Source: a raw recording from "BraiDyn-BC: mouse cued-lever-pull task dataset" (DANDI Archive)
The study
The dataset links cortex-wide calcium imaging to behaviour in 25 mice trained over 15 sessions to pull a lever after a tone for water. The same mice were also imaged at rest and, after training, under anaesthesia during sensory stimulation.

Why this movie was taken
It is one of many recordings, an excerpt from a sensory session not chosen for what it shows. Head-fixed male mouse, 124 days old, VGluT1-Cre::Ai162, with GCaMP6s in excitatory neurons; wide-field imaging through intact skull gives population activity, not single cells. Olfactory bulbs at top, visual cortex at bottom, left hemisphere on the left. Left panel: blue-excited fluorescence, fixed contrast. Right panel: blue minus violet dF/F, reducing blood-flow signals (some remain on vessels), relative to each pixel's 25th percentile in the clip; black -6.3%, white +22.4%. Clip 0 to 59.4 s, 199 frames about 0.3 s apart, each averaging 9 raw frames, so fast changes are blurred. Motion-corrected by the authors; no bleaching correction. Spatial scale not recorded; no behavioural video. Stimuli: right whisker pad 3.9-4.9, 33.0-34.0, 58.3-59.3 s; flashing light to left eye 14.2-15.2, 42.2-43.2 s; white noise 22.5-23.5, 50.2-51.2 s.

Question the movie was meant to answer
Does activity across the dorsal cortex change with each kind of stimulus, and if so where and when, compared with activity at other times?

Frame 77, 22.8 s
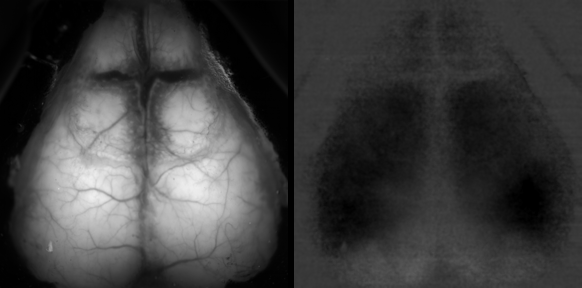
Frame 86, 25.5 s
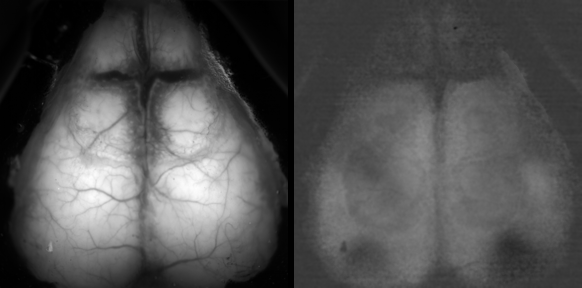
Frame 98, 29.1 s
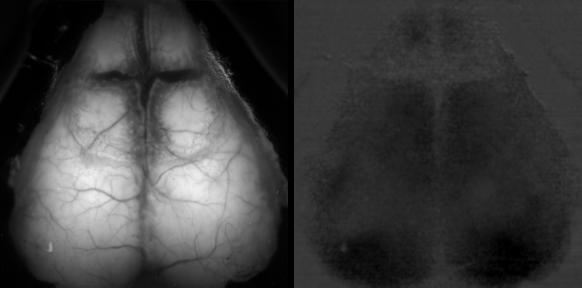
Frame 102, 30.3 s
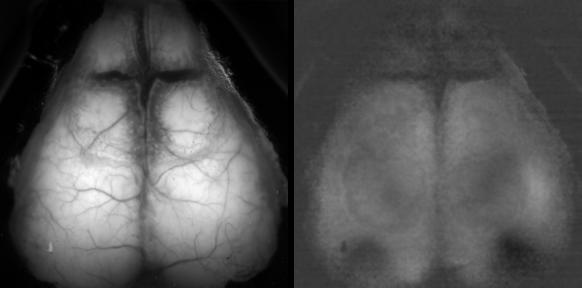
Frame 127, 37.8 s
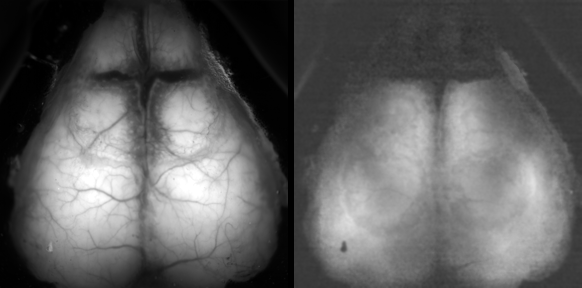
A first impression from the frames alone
A locally silent sector appears to move from lateral to visual cortex over several seconds, outlasting intervening active waves. Seen: on the right, a low spot lies in posterolateral cortex at 20.1 s, is the darkest site at 21.9-22.8 s, and by 23.7-25.2 s the lowest site has become visual cortex, where it stays until 30.3 s. On the left, a similar sequence appears later: lateral cortex fails to join the 50.7 s wave, is lowest at 52.5 s, the low lies more posteriorly at 54.3 s, and left visual cortex is the low spot at 55.2-56.4 s. Ordinary up and down states here last about a second, so a low sector that shifts between areas across several waves implies a slower process. Inference: sequential loss of thalamic drive, a slow potassium or adenosine-like refractory process, or a travelling vascular response. The notes treat the lateral and visual lows as separate facts. Two apparent sequences in one clip could be coincidence.

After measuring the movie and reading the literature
Lateral and visual lows alternate; no travelling silence
In one anaesthetised mouse, side and visual areas of the cortex each join some slow brain-wide waves weakly, but none of the 8 switches tested from one to the other passed through the cortex between them, so the silent patch that seemed to travel is most likely two separate dips.

Under anaesthesia this mouse's cortex is swept by waves, 22 in this clip. The first reader saw a silent sector that seemed to move from lateral to visual cortex, outlasting several waves. The lows are real; the movement and the special persistence are not supported.

Seen: with each pixel's share of the cortex-wide signal removed, lateral cortex is low at 19.5 and 50.7 s and visual cortex at 25.5-30.3 and about 55 s, by 4 to 8% dF/F. They are present in blue fluorescence alone, although violet subtraction deepens the right visual low by about two points. They are weak joining, not silence: right visual cortex still rises and falls with the waves at 24-30 s.

Corrected: the lateral 'darkest site' at 21.9-22.8 s is clipped display in a high-gain area. Visual lows were mostly bilateral (8 of 10 waves), lateral ones mostly not (3 of 12).

Movement: 0 of 8 lateral-to-visual switches passed through the cortex between, using a test that found 77-80% of injected moving lows and 0-1% of jumping ones. On the left the minimum touches the middle at 53.7 s but returns to lateral cortex before visual cortex becomes lowest.

Persistence: low waves do not cluster in longer runs than shuffled waves (p=0.12 to 0.66), so a slow process across waves is not required.

Order: lateral-low waves were followed by visual-low waves in 8/9 right and 4/5 left cases, near the base rate; the reverse was 6/8 and 2/8. Lag asymmetry was at chance (p=0.78), with low power.

Against this reading: the same mouse the previous day had 3 of 9 switches through the middle and lateral lows leading visual ones (asymmetry p=0.069). The two other anaesthetised mice had 0 of 19 and a negative lag; the two awake movies had 1 of 15 and a positive lag asymmetry. In this clip the right lateral and visual areas were often low together, so they are not independent.

Untested: why an area joins weakly, and whether it responds weakly or late within 0.3 s frames. Prior visual activation did not precede visual lows. Raw violet and full-rate data were not available.

The source paper reports trial-averaged maps, not this. Local asynchrony within apparently global waves is published in rats, and local slow waves in mice. Full 15 min sessions at full rate from all 25 mice would settle the remaining doubt.

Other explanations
1) A genuinely migrating low-excitability zone: about 5% in this clip. For: left sequence, and the previous-day session of the same mouse (3 of 9). Against: 0 of 8 here, 0 of 19 in other anaesthetised mice, p=0.78.
2) Visual depression after prior visual activation (visual high 16-22.5 s, then low 24-31 s): about 8% as a contributor. Tested: visual level 1.5-6 s before visual-low waves was 0.04 and 0.01 SD, against 0.09 and 0.06 before all waves (n=7 each side), so no excess activity preceded lows; in the previous-day movie it was lower, not higher (-0.48, -0.53).
3) Travelling vascular response: about 3% as main cause. Lows survive in blue alone (right lateral -5.3 vs -5.4 corrected; left lateral -6.5 vs -6.5; right visual -5.4 vs -7.5 at 27.9 s). Inferred violet rises about 3% in right visual cortex, deepening that low by about 2 points. Raw violet not available.
4) Display and gain: explains the 21.9-22.8 s 'darkest site' (about 85%), not the other lows.
5) Timing differences between frontal and posterior wave patterns, blurred by 0.3 s averaging: about 30% as a contributor, most likely on the left at 53.7-54.3 s, when frontal cortex is active and posterior cortex low. Not tested.

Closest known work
Nearest: PMC7835516 (passages opened): wide-field calcium in isoflurane rats; bursts are not globally synchronous, with shifting foci, persistent local asynchrony and high homotopic correlation. Same: local differences within apparently global activity. Differs: rat, burst suppression, other drug, onsets rather than weakly joined waves. What is left as new here is only a description in this mouse under this drug mix; no new phenomenon.
PMC5401891 (passages opened): mouse voltage imaging; slow waves may be local with neighbouring areas in different states. Differs: analyses waves recruiting at least 50% of cortex.
PMC9722264 (passages opened): mouse wide-field; slow waves can be local, refractory period about 2 s. Differs: about evoked waves after a spontaneous one.
PMC4686423 (passages opened): thalamic reticular stimulation gives spatially restricted slow waves with silence of tens to hundreds of ms. Differs: optogenetic.
PMC11116703 (passages opened): group ICA separates visual and somatosensory components in anaesthetised and awake mice. Differs: not about lows.
PMC10011502 (passages opened): mouse wide-field wave modes and adaptation models; no skipped sectors in passages read.
PMC8055070 (not opened; abstract): heterogeneous wave directions in anaesthetised mice.

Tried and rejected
Minimum tracking after gain regression; blue-only repeat; violet inferred from the two panels; lateral-to-visual kymographs. Space-time asymmetry against phase-randomised surrogates (main p=0.29 and 0.11; other6 R p=0.04, other4 R p=0.01; its injected control was unreliable, so not relied on). Lag correlation against circular shifts (low power). Event-triggered visual means (previous-day session R p=0.05, L p=0.00 in the reader's direction; left hemisphere of this clip p=0.44; right undefined at clip end). Switch counts and gaps: 4 each way per hemisphere, which alternation forces, so uninformative; gaps overlap. Two spatial modes explain 91-98% of path residual in the chosen windows, but smoothness favours this, so not used as evidence. A check added run-length shuffles, per-wave counts, prior-activation test and the controlled moving-versus-jumping test. Other6 L visual runs (p=0.032) and other2 L lateral runs (p=0.037) exceeded shuffles, uncorrected over 24 tests. ROI and path positions were set from the midline, not atlas-registered; two path ends lay just outside the mask.
Processing: the per-pixel 25th percentile adds only a constant and cannot create changing lows; 9-frame averaging could turn brief wave timing differences into lows; clipping produced the 21.9-22.8 s dark site; violet subtraction deepened the right visual low; a 59 s excerpt with two hand-picked sequences can easily suggest an order.

